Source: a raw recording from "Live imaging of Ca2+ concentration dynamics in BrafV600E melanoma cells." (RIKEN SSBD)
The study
The authors ask what triggers Ca2+ transients in mouse tumour cells, used as a proxy for prostaglandin E2 secretion. Besides intravital and whole-mouse imaging, six culture dishes of parental or Tbxa2r-knockout melanoma cells were filmed in sequence as medium and then thromboxane receptor agonists were added.

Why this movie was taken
It is the 10 nM I-BOP (thromboxane A2 receptor agonist) step in a knockout dish, whose cells lack that receptor; "KO3" in the file name is not explained. Cells are cultured, serum-starved BrafV600E mouse melanoma cells expressing GCaMP6s (brighter when cytosolic Ca2+ rises). Wide-field, 40x, 0.568 µm per pixel; 19 frames about 10 s apart (4 s exposure), 0 to 180 s. Medium only was recorded 4 min earlier; no washout is recorded. The addition time is not recorded (inferred: around the start). Left: GCaMP6s in grey, fixed contrast, gamma 0.7. Right: dF/F of the same field, black (0) through red and yellow to white (1 or more); F is each pixel's 20th percentile, field-wide changes subtracted. Movement and focus shifts also appear in dF/F; a rise lasting the whole movie does not. Images are binned 5 x 5 and lightly smoothed; events shorter than the frame interval may be missed.

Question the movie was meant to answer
Does cytosolic Ca2+ change in receptor-knockout cells during the 10 nM I-BOP recording, and if so, in which cells and when?

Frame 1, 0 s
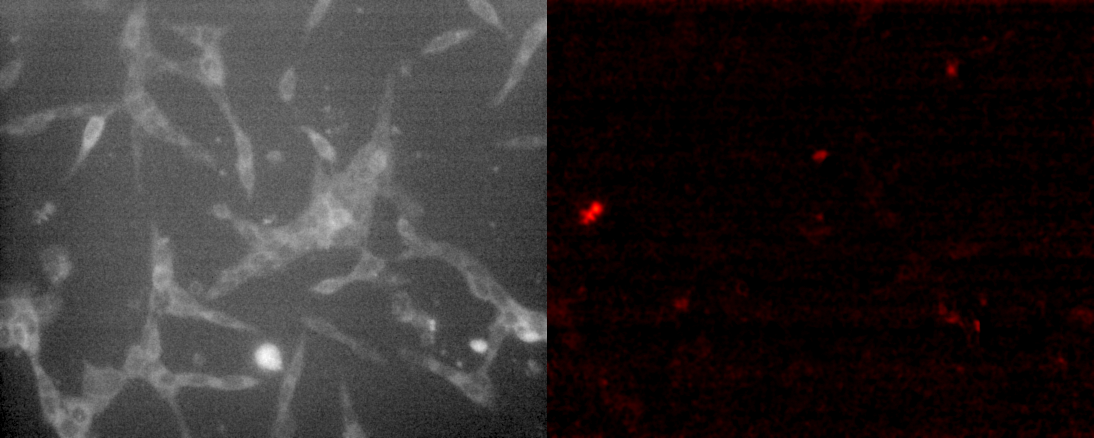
These BrafV600E melanoma cells grow as spindle-shaped and branched cells, some solitary and others packed into cords and a central cluster. Their cytosolic GCaMP6s leaves many nuclei as darker ovals. In cells that carry the thromboxane receptor, agonist is known to act mainly through Gq and phospholipase C: IP3 releases Ca2+ from the ER, and entry across the plasma membrane can prolong the rise. Ca2+ can then help cytosolic phospholipase A2 free arachidonic acid, the precursor of PGE2, which is why Ca2+ serves as a proxy here. These cells lack Tbxa2r, so the dish tests whether I-BOP needs that receptor; any activity would have to arise spontaneously or by another route.

At this first time point the spread cells are quiet, with dF/F near zero across the cords and the central cluster. The strongest signal comes from a small, lumpy body lying apart from the spread cells, probably a cell fragment or a blebbing, dying cell; a Ca2+ rise, movement or a focus change could each produce it. Weaker spots also fall mostly on small bodies. Two rounded, very bright cells may be dying, dividing or rich in sensor, but they show little dF/F, so brightness alone does not indicate a transient.

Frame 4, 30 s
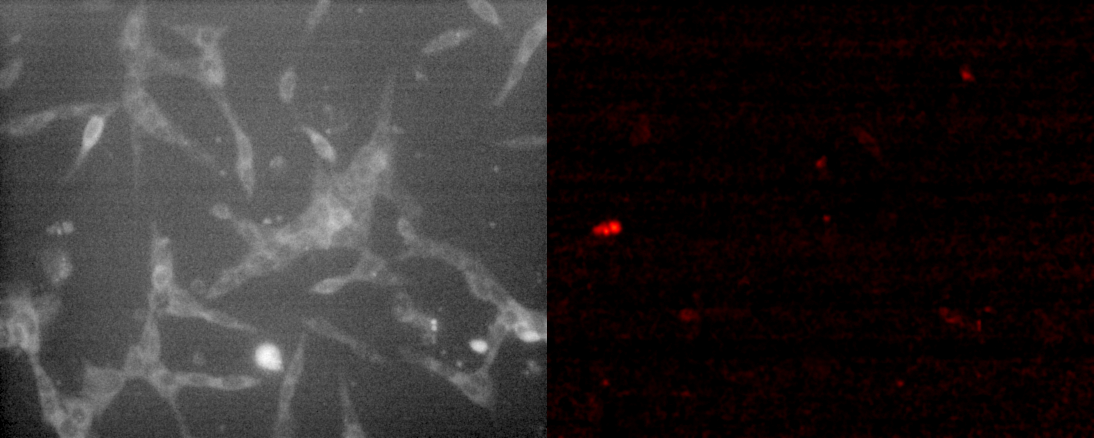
The attached knockout cells stay quiet through the first 30 s: the cords and the central cluster show no sustained or spreading dF/F rise. Two solitary spindle cells have a faint signal at 30 s, but it is close to the flicker between frames and cannot be called a transient.

The lumpy body apart from the spread cells travels about 13 µm and turns as it goes, so its strong dF/F is best explained by bright material entering pixels that are usually dark. This favours movement among the options left open at 0 s, although a Ca2+ change inside it is not excluded. A second small body, near the upper cells, drifts about 9 µm in a similar direction, so both are probably loose fragments or detached cells carried by the medium, perhaps stirred by the addition.

In receptor-bearing cells, Gq-driven release usually starts within seconds to tens of seconds of agonist arrival. The quiet fits receptor loss, but the arrival time is unknown.

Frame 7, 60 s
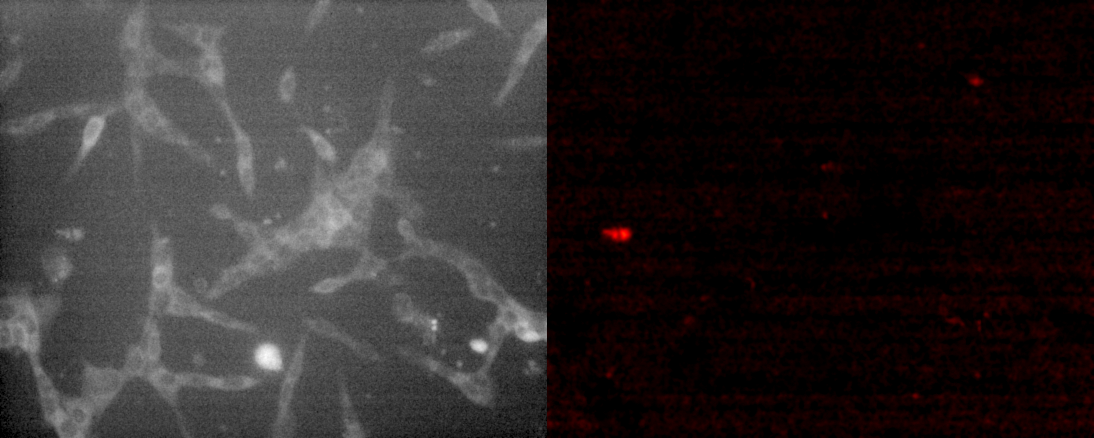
The attached knockout cells still mount no Ca2+ response at 60 s, with dF/F in the cords, central cluster and spindle cells at background. The faint signal in the two solitary spindle cells persists at 40 s, when similarly weak patches appear on other cells, then fades. Changes this small could come from flicker or a slight focus shift, although a very weak Ca2+ fluctuation cannot be ruled out.

The lumpy body keeps drifting and slowly turning, and the small body near the upper cells follows a nearly parallel course; each covers about 6–7 µm in these 30 s, more slowly than before. A dim body beside the lower-left strand also creeps along, so its faint signal is another passing particle and not a cell's transient. Parallel motion of separate bodies strengthens the case for carriage by the medium, and the slowing fits stirring that is dying down.

If I-BOP arrived near the start, the usual window for prompt Gq-driven release has largely passed, which fits receptor loss. This dish alone cannot confirm that active agonist reached the cells.

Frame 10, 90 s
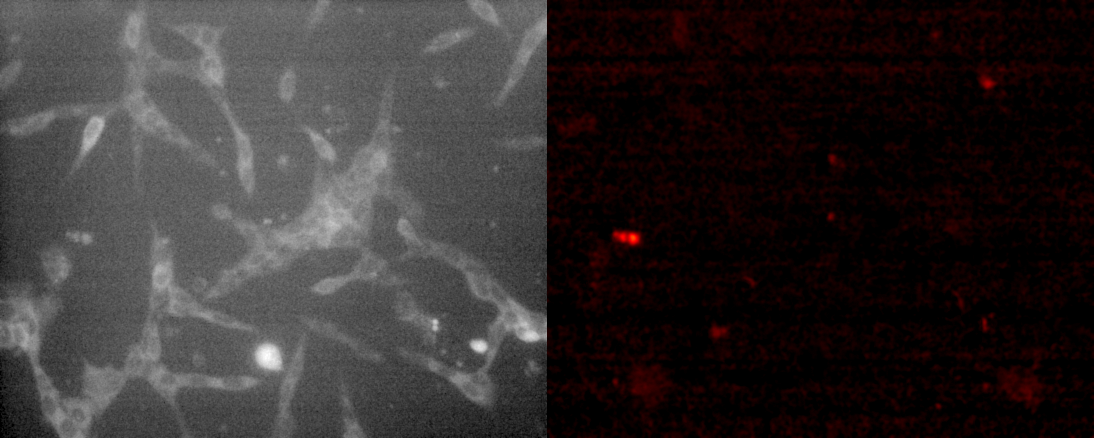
A few attached knockout cells now show a weak, cell-wide GCaMP6s increase, the first candidates for a real Ca2+ change in this dish. A broad cell in the lower-left strand is faintly raised at 70 s, weaker at 80 s and clearer at 90 s. A cell near the top of the upper-left strand and another at the lower end of the right-hand strand stand out only at 90 s, each about 6% above baseline. The patches fill cell bodies that do not visibly move, so a small cytosolic Ca2+ rise is plausible, but a local focus change remains possible and later frames must show whether they last.

The rises are far apart and most neighbours stay near baseline, unlike a prompt dish-wide agonist response. If real, they are probably spontaneous activity or another receptor's signalling. Fainter patches on cells right of the central cluster at 70 s are gone by 80 s, so they do not count as events.

The lumpy body and other small bodies keep drifting, carrying their dF/F with them. The one beside the lower-left strand speeds up to 5–7 µm per 10 s, so the medium is still moving and a late arrival of agonist cannot be ruled out.

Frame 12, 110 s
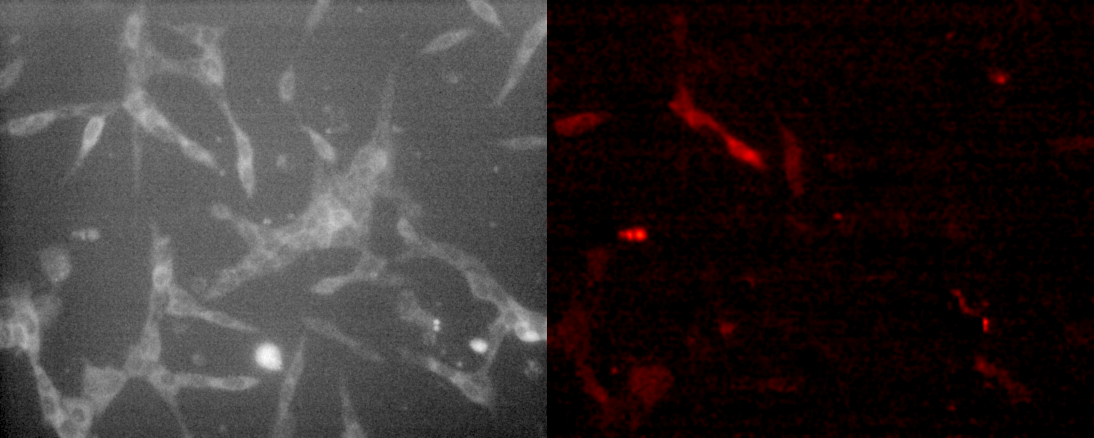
A clear Ca2+ rise now develops in a knockout cell, or two end-to-end cells, running diagonally down from the upper-left branch point. GCaMP6s dF/F is weak at 100 s, strongest in the lower body, and by 110 s fills the whole length. The cell brightens without visibly moving, so cytosolic Ca2+ entry or release is far likelier than motion or focus.

The spindle cell at the end of the neighbouring strand and the cell at the left edge rise more weakly, while the broad lower-left cell stays raised. The central cluster remains quiet. This local, staggered pattern suggests spontaneous activity or signalling between neighbours, perhaps by released ATP or gap junctions; late I-BOP action on another receptor is not excluded.

The right-hand candidate from 90 s fades by 100 s, and the later streak lies elsewhere along that cell, so it no longer counts as a sustained rise. The thin lines nearby trace edges, which suggests small movements.

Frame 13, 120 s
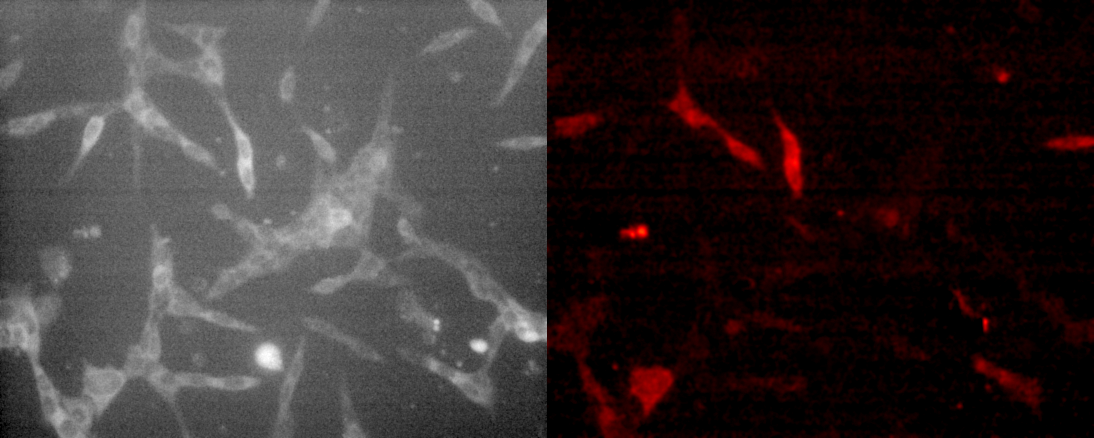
Cytosolic Ca2+ rises are now spreading through more knockout cells, each on its own schedule. The spindle cell at the end of the upper strand, only faint at 110 s, brightens throughout its body in GCaMP6s as well as dF/F. In the diagonal pair beside it the upper body is still climbing while the lower body has just passed its peak. The broad lower-left cell more than doubles its signal, adjoining cells in its strand rise too, and the lower-right cell brightens along most of its body. These cells keep their positions, so Ca2+ entry or release fits better than motion.

A solitary spindle cell at the right edge also rises clearly within one frame. It has no visible contact with the other active cells, but it runs out of view, so gap junctions cannot be excluded for it. A diffusible signal such as ATP, independent spontaneous activity, or late I-BOP action on another target or on residual receptor also remain possible. Inside the central cluster one rounded cell brightens distinctly while its neighbours stay near baseline, so the response is still far from dish-wide.

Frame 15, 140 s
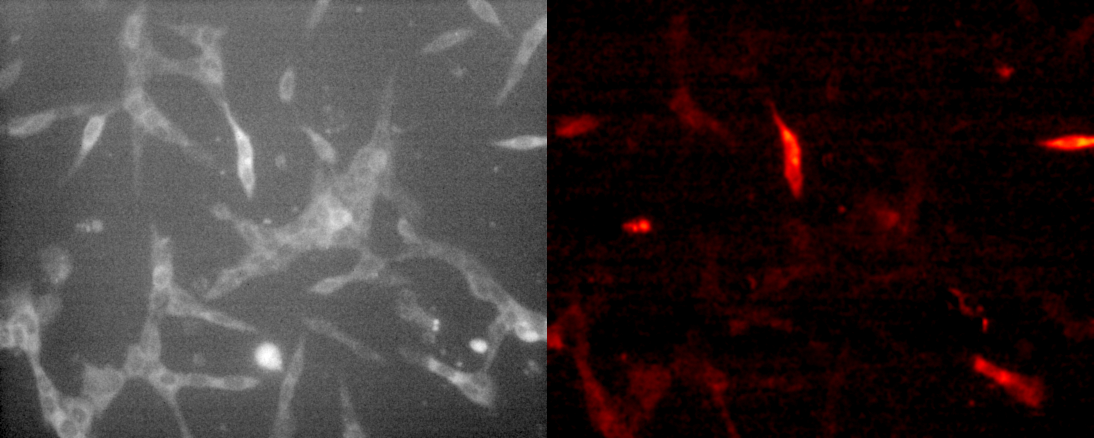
The knockout cells' Ca2+ rises are proving to be separate transients at different stages. GCaMP6s dF/F keeps climbing in the spindle cell at the end of the upper strand and in the lower-right cell, while the right-edge cell jumps by 130 s and stays high. A cell in the group at the left margin also reaches its highest level at 140 s. Meanwhile the diagonal pair recovers: the lower body, strongest first at 100 s, is near baseline by 130 s, whereas the upper body, which peaked at 120 s, is only about halfway down by 140 s. That staggered decline favours two cells in sequence. The broad lower-left cell also falls sharply by 140 s, although cells in its strand stay raised.

Pumps returning Ca2+ to the ER and out of the cell probably drive these declines, since GCaMP6s itself loses its signal with a half-time of about 0.3 s at 37 °C (PMC5138832), far faster than these falls. In the central cluster the rounded cell stays raised for a third frame while most of its neighbours barely change. Staggered transients fit spontaneous or local paracrine signalling, but do not exclude a late agonist effect.

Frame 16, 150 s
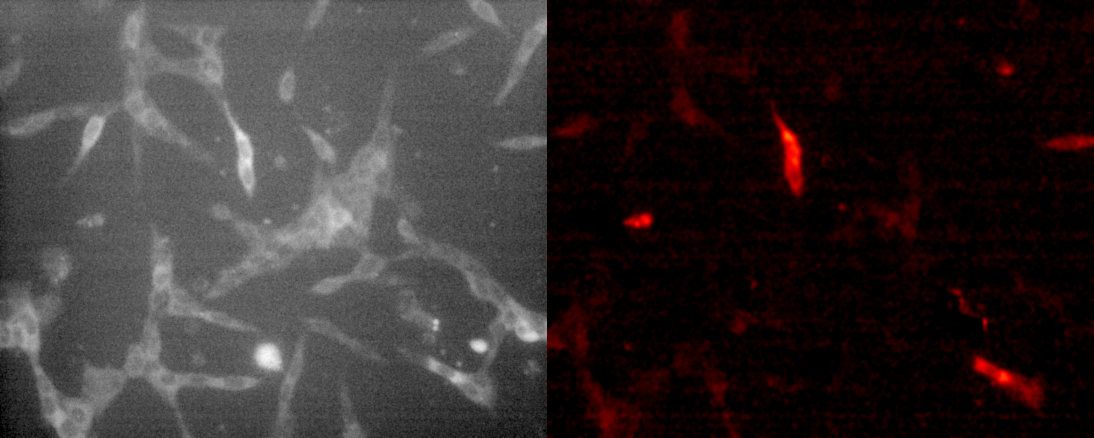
Recovery now outweighs new activity, as several knockout cells bring cytosolic Ca2+ back down at different rates. The right-edge cell loses much of its GCaMP6s dF/F within one frame, after about 20 to 30 s of elevation, and dims in the raw signal without moving. The left-edge cell falls by about half, the lower-left strand fades, and the rounded cell in the central cluster also starts down after about 30 s. The spindle cell at the end of the upper strand has only just begun to fall, while the lower-right cell is still at its peak along its upper body and steady, at a lower level, toward its lower end. That spread argues against a field-wide focus change.

Pumping into the ER and out of the cell probably outpaces Ca2+ supply where the fall is fast; slower cells may still have release or entry under way. No new strong transient starts. Separate, self-limited transients fit spontaneous or local signalling, but their late clustering leaves a delayed effect of the addition possible.

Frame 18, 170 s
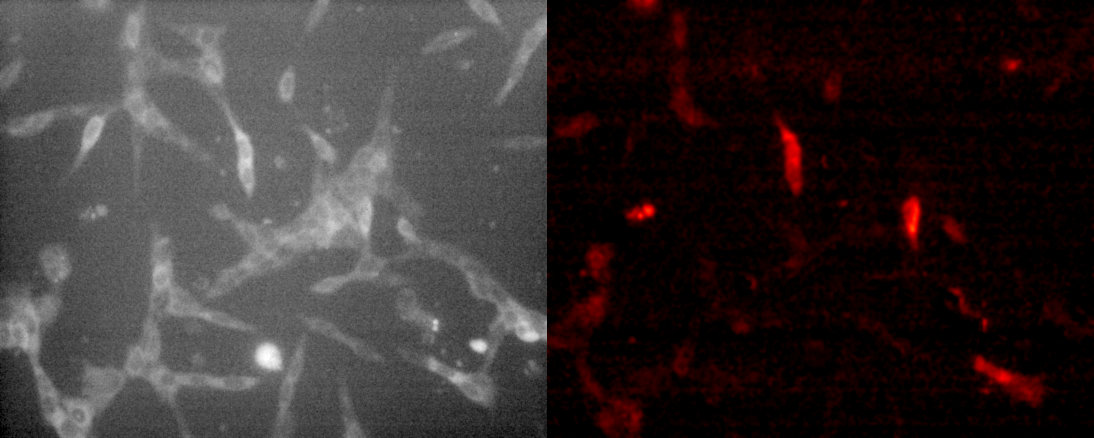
Cytosolic Ca2+ rises now start in cells that had been quiet, so the fading at 150 s was not the end of activity. A slender cell at the right margin of the central cluster rises by 160 s and strengthens by 170 s, when it also stands out in raw GCaMP6s without moving. It lies about 11 µm from the rounded cluster cell, whose own transient ends over the same frames, and the cell across the narrow gap, at the head of the right-hand strand, rises weakly at 160–170 s. This sequence among close neighbours fits a local signal such as released ATP or passage through gap junctions, but coincidence is possible. A cell at the top edge also rises, and an isolated rounded cell above the left-hand group, near baseline at 150 s, brightens steadily along with cells below it.

The right-edge cell is back near baseline by 160 s, whereas the upper spindle cell and lower-right cell decline slowly, so Ca2+ clearance or continuing supply probably differs between cells. This asynchronous recruitment resembles spontaneous or paracrine activity; without Tbxa2r, any I-BOP effect would need another target or residual receptor.

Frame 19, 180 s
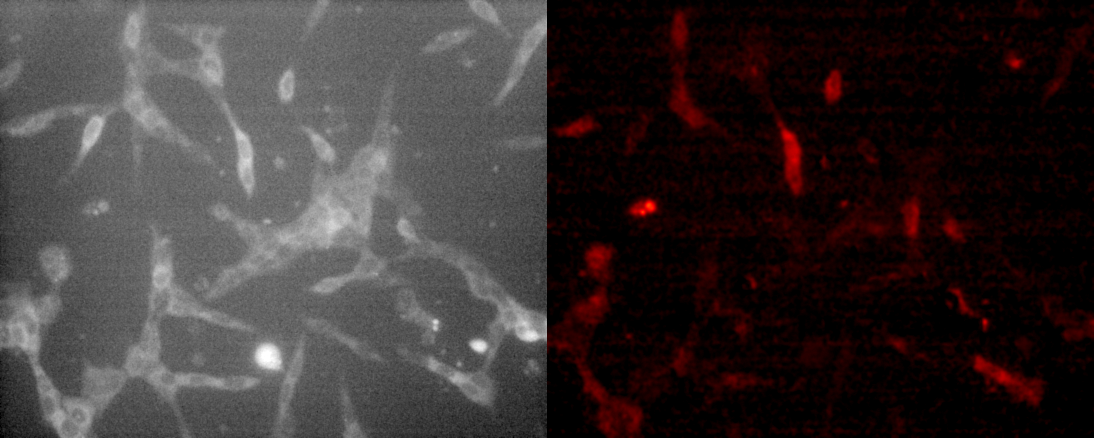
The knockout cells end the recording still active, with cytosolic Ca2+ falling in one cell as it rises in others. The slender cell at the margin of the central cluster loses much of its GCaMP6s dF/F within one frame, so its transient is brief and Ca2+ clearance probably now exceeds supply. Its neighbour across the gap stays raised and strengthens slightly. The small oval cell above, weak at 170 s, now brightens throughout its body without moving; having no visible contacts, it fits independent activity or a diffusible signal better than gap junctions. The isolated rounded cell above the left-hand group is still climbing, and the branch-point cell of the diagonal pair is modestly raised again. The top-edge signal is gone, while the upper spindle and lower-right cells are still recovering slowly. Faint haze across the cluster could be slight focus drift.

Overall, Ca2+ changes in a scattered subset, mainly after 90 s, without a dish-wide response. That fits loss of Tbxa2r signalling, with probably spontaneous or paracrine transients, but the unknown addition time leaves a late-arriving or off-target I-BOP effect open.

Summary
In receptor-bearing cells, thromboxane agonist is known to act through Gq, phospholipase C and IP3 to release ER Ca2+, usually within seconds to tens of seconds. These Tbxa2r-knockout cells show no dish-wide response: attached cells stay near baseline through 60 s, while drifting bodies carry most of the dF/F. Weak candidates appear at 70–90 s. Clear rises follow from 100–110 s in the diagonal pair at the upper-left branch point, then by 120 s in the upper spindle cell, the broad lower-left cell, the lower-right cell, the right-edge cell and one rounded cell inside the central cluster.

Each cell keeps its own schedule. The lower diagonal cell recovers by 130 s, the broad cell by 150 s and the right-edge cell by 160 s; the upper diagonal cell falls only part of the way, and the upper spindle and lower-right cells remain raised at 180 s. New rises start at the margin of the central cluster by 160–170 s, in a rounded cell on the left from 160 s and in a small oval cell by 180 s. Pumping into the ER and out of the cell probably ends each transient; its trigger is unknown, perhaps spontaneous or paracrine signalling.

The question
Partly. Cytosolic Ca2+ does change, in a scattered minority of knockout cells, mainly after 90 s: under 1% of the cell-covered area is raised by 8% or more through 90 s, and about 13% at 130 s. GCaMP6s brightens through whole bodies that stay in place, so motion explains the strong events poorly.

The movie does not show whether I-BOP caused them. At 10 nM the agonist is above its EC50 of about 2 nM at the thromboxane receptor (PMC13039517), so working receptors should have responded. The addition time is unverified, however, and drifting bodies turn onto a new course at about 80–110 s, so a late arrival or a flow stimulus just before the rises cannot be dismissed. Other recordings argue against a simple drug effect: the same field filmed about 8 min later in 500 nM I-BOP shows far fewer transients (never more than about 1% of the cell area), a second knockout dish at 10 nM shows sparse events scattered through the recording, and parental cells fire before any addition. The 500 nM step followed earlier doses, so desensitisation of some other target is possible, and brief or movie-long rises could be missed. This dish's medium-only recording is still needed.

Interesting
1. Neighbouring cells may recruit one another: the lower cell of the diagonal pair peaks and recovers before the upper, and activity passes from the rounded cluster cell (120–150 s) to the slender cell about 11 µm away (160–170 s) and the cell across the gap (160–180 s). Released ATP or gap junctions could explain this; confidence is low to moderate, as the gap cell was also faintly raised at 100 s. Apyrase, P2-receptor blockers and gap-junction inhibitors would test it, with event timing compared against shuffled positions.

2. Transient durations differ: the right-edge cell stays high for about 20–30 s, the upper spindle cell for a minute or more. The difference is clear; its cause, perhaps continuing entry or slower clearance, is a guess. It may matter for PGE2, since in MDCK cells only about one Ca2+ transient in ten triggers a detectable PGE2 discharge (PMC10945702). Faster imaging in Ca2+-free medium, or with blockers of store-operated entry, would help.

3. Some cells may fire again: the upper-left branch-point cell and the lower-left strand fade by 150–160 s and are brighter at 180 s. This could be slow oscillation, but confidence is low because focus drift could contribute. Longer recordings with a Ca2+-insensitive reference fluorophore would decide.

